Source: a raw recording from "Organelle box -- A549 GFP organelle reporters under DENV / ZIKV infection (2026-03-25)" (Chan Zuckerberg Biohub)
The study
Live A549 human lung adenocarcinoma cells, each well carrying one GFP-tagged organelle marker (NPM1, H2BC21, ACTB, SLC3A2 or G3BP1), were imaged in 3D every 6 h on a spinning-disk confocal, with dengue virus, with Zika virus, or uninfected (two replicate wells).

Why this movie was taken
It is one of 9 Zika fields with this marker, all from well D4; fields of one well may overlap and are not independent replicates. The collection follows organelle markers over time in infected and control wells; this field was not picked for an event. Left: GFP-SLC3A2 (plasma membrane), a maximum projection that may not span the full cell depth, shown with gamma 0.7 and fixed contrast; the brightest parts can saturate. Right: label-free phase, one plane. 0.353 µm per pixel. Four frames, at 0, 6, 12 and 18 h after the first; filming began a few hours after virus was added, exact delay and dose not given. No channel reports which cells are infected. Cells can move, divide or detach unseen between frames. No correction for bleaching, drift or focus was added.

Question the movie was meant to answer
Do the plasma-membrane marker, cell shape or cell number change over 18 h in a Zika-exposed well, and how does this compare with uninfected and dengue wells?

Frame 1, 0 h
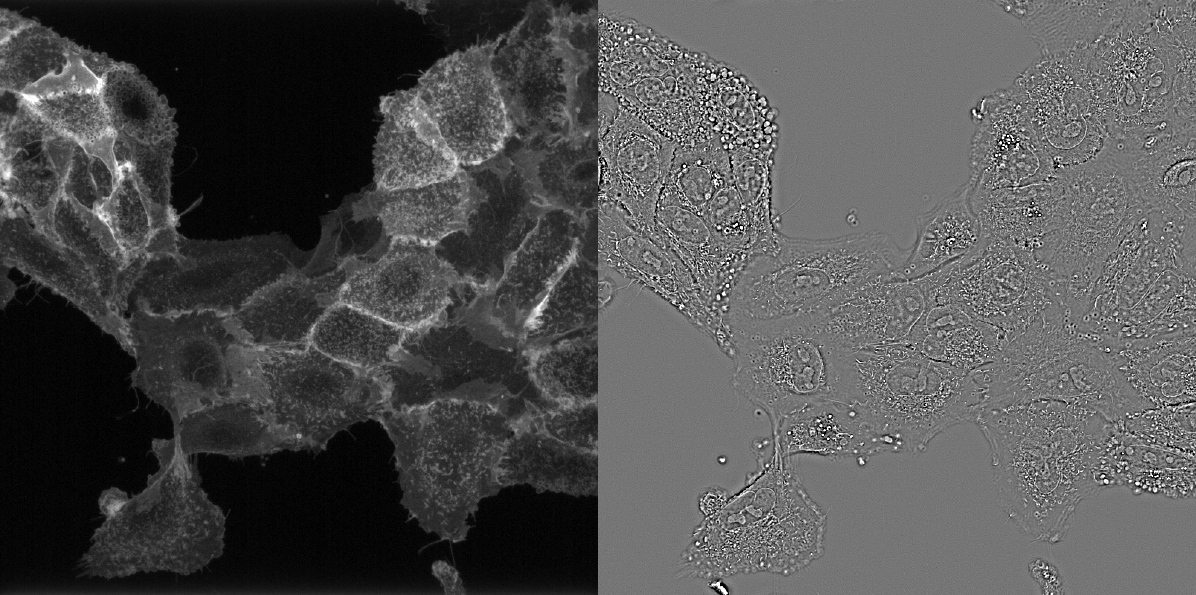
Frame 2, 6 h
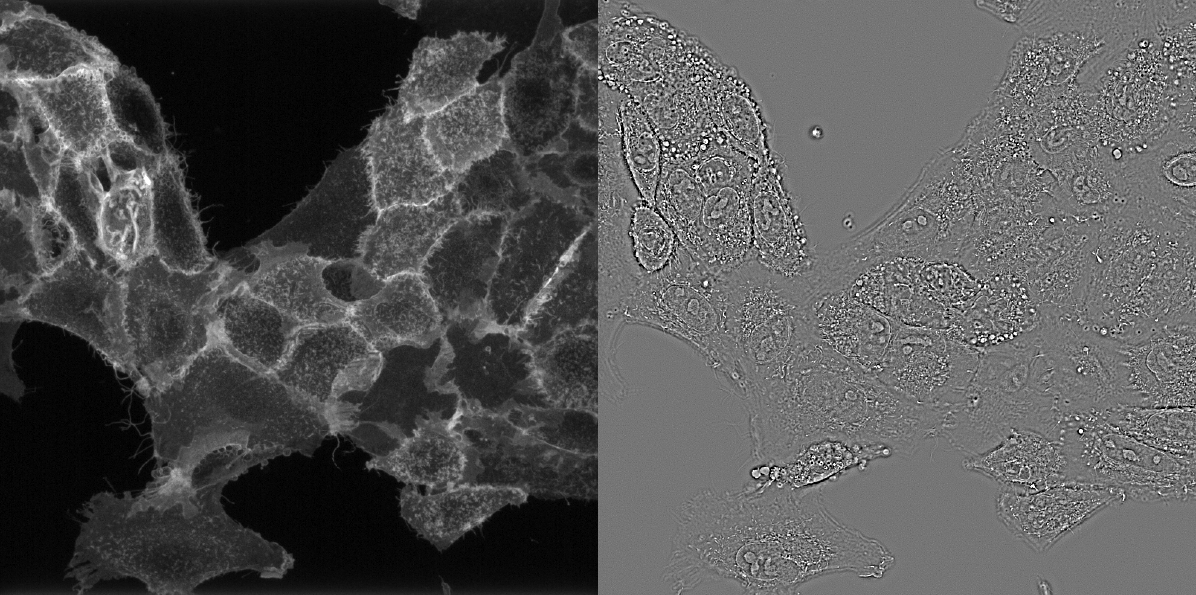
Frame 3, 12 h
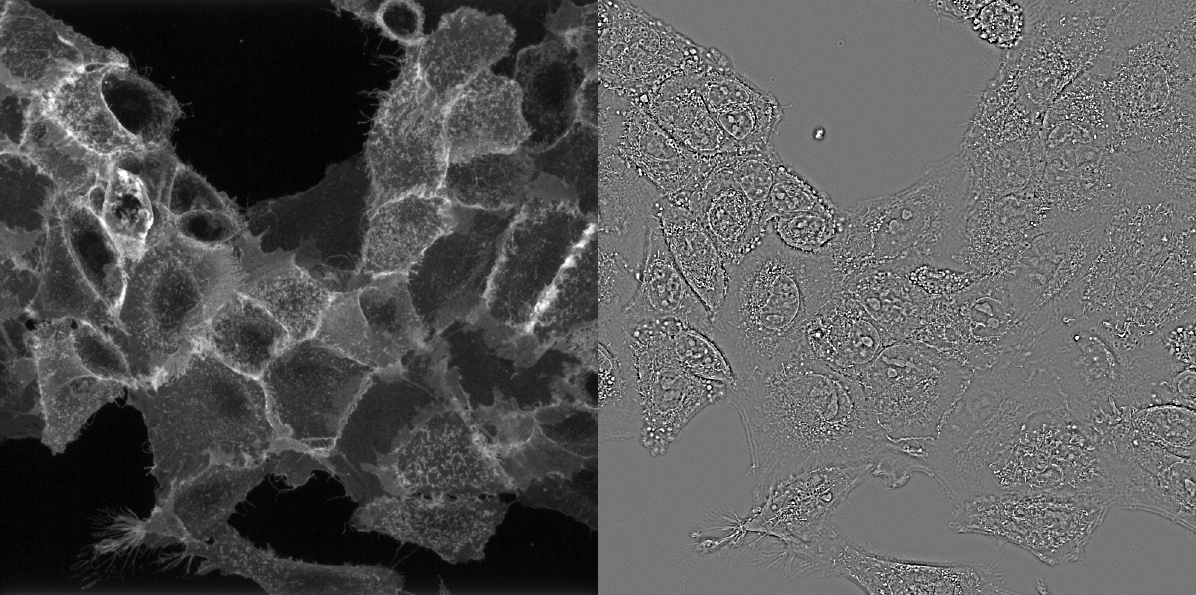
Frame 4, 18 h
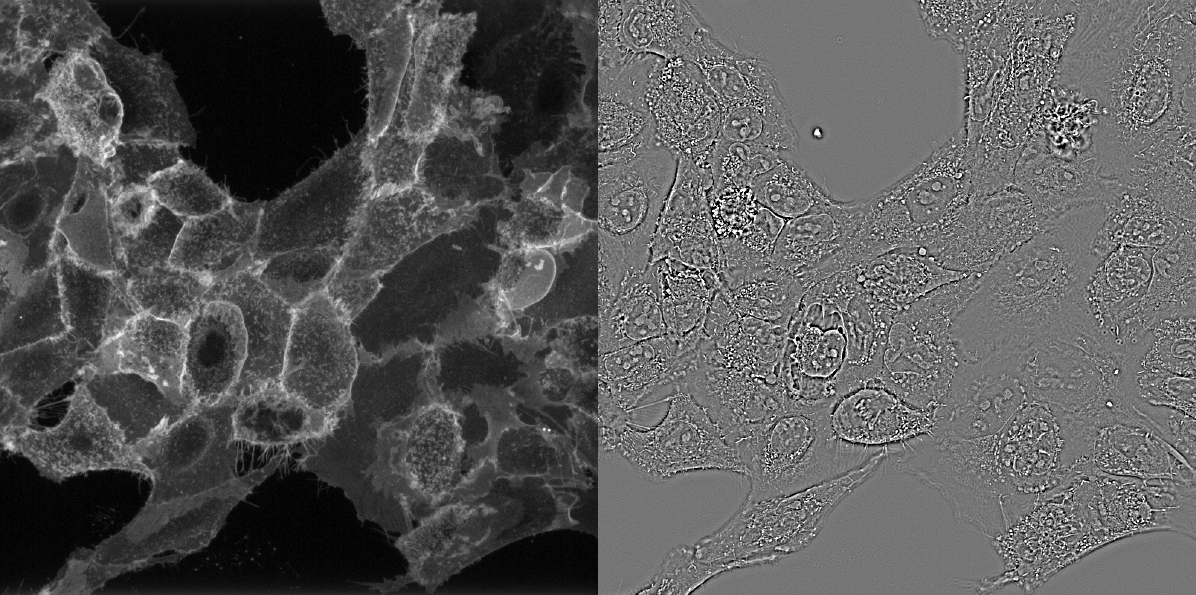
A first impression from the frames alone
Surface membrane folds into winding ridges 6-12 h before the same position holds a dense clump. At 6 h a compact cell carries thick, winding SLC3A2-rich ridges over a nucleus with visible nucleoli. At 12 h the ridges are knobbly patches around a dark centre, and phase shows a granular disc. At 18 h a small folded ring over coarse granules lies within a few micrometres. If this is one cell, gross surface refolding comes well before collapse, which is slower than the terminal blebbing usually seen in apoptosis. Loss of cell volume with membrane area conserved would make such folds, but the outline has not narrowed at 6 h. Compression by crowded neighbours, or a second cell lying on top, could also produce them.

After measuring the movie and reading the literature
Surface folds in crowded or compact lung cells
One cell in a Zika-exposed well shows winding surface folds at 6 h and a granular clump lies at the same place at 18 h, but similar folds appear in other cells, including an uninfected one, and only one of the three folded cells with later frames had a clump at its position.

The tests that would decide this, a z-stack, frequent imaging and a death reporter, cannot be run on these files, and the control that could be run went against the suggested meaning. A compact cell in uninfected field 1_4 shows winding surface folds at 0 h, stronger in relative contrast than those of the main cell (99.4th against 86th percentile of their frames). Virus is therefore not required.

The observation itself holds. A compact A549 cell in a Zika-exposed well is mottled at 0 h. At 6 h thick ridges wind over a single sharply focused nucleus with large nucleoli. The longest is 2.9-3.6 times its surroundings on 7 of 7 transects and about 0.7-1.4 µm wide. At 12 h there are knobs round a dark centre over a granular disc; at 18 h a ring of about 14 µm surrounds coarse granules. Successive structures lie 3-4 µm apart and the stage moved about 1 µm.

I found four clear folded cells or pairs by eye in six movies: this cell, a neighbour in the same frame, a couple in ZIKV_5 at 18 h, and the uninfected cell. Three have later frames, and a dense clump lies at the position in one of three. At the uninfected position, spread cells with ordinary nuclei follow; at the neighbour's, a smooth cell. With 6 h gaps identity is insecure in all three, so this weakens, and does not refute, a premortem reading. The ZIKV_5 couple has visible nucleoli, but its fate is unfilmed. In favour of something special about the main cell, its ridges are thicker and brighter than most, and the comparison cells are rounder in phase.

No change in frequency with Zika can be judged: one Zika well, no infection reporter, sparser uninfected fields (cover 0.65-0.68 against 0.80-0.96 at 18 h). Granular clumps also occur in the dengue field.

The best account, inferred, is surplus membrane folding on compact or tall cells. The projection may omit cell tops (record), which would expose dark interiors, and it can superpose layers, so dorsal, ventral or overlying membrane cannot be separated. The nearest opened paper, PMC4807848, describes surplus surface stored as folds and bleb-like protrusions on rounding; PMC4490354 shows dorsal and ventral reservoirs. What remains new is small: long winding ridges in unmanipulated A549 cultures, with and without virus. Slow death and an overlying or engulfed cell (PMC5624876) remain possible for this one cell. Wild-type A549 confluency was unaffected by low-dose Zika over six days in PMC7349056, weak evidence against virus-driven death.

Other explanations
1. Folds as an early stage of slow death (about 0.12). For: position within about 3-4 µm, granularity rising at 12 and 18 h. Against: normal nucleus at 6 h; clump in 1 of 3 followed positions; identity unproven. The ZIKV_5 pair's fate is unfilmed and cannot count either way.
2. A second cell or sheet lying on, or inside, the first (about 0.13). For: crowding, round disc then ring, nucleus adjoining the clump at 18 h. Against: one nucleus, crisply in focus, under the ridges at 6 h.
3. Instrument artefact (under 0.05): drift about 1 µm, ridges unsaturated, field GFP mean rises 43 to 58. Projection is a separate matter: it can superpose dorsal, ventral and neighbour membrane and can produce the dark centres, though not ridges from a smooth single membrane.
4. Mitotic or post-mitotic state: the ZIKV_5 couple, joined by a bright septum, and the rounded uninfected cell may be linked to division; the main cell at 6 h is not in mitosis (large nucleoli).
5. Zika-caused folding: the uninfected example counts against any requirement for virus; a change in frequency is untestable (one Zika well, no reporter, uninfected cover 0.65-0.68 against 0.80-0.96 at 18 h).

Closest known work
Nearest: PMC4807848 (opened, passages): cells going from spread to rounded carry surplus surface in folds and bleb-like protrusions. Same: folded surplus surface in compact cells. Differs: trypsin-rounded CHO cells, small protrusions, fast rounding; no virus or fate. Left as new: only that long winding SLC3A2-rich ridges occur in unmanipulated A549 cultures, with and without virus.
PMC4490354 (opened, passages): adherent cells store surplus membrane in 0.5-1 µm reservoirs after stretch release (resorbed within about 2 min) and about 2 µm ventral dilations after osmotic change. Same: dorsal or ventral storage. Differs: imposed mechanics, round structures.
PMC7349056 (opened, passages): Zika-infected A549; shrinkage and blebbing; wild-type confluency unaffected over 6 days at low dose, death chiefly without RIG-I. Differs: no surface folding; dose and strain may differ.
PMC5624876 (opened, passages): entosis in A431 and MCF7, inner cell degrades over many hours. Differs: cell lines; no winding ridges in the passages read.
PMC10329692 (not opened; abstract only): stressed neuronal cells can recover from blebbing.

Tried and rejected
- My first draft said no clear folds in uninfected fields. Zooming showed a clear example in uninfected1_4 at 0 h; corrected. It also called the ZIKV_5 pair smooth at 12 h; the pair at that place already has a bright frilled flap; corrected. Ridge width corrected.
- Automated searches mostly find borders and junctions. They recover the main cell and the ZIKV_5 pair but miss the folds of the uninfected cell, so they give no rate and no proof of absence. Counts are by eye, not blinded.
- Local phase variance for clumps flags every condition, including dense normal granules; not used as a count.
- Whole-frame registration reflects cell movement; replaced by a debris particle after a first attempt hit the window edge.
- Searches for flavivirus effects on SLC3A2 and folds before death: nothing directly matching.

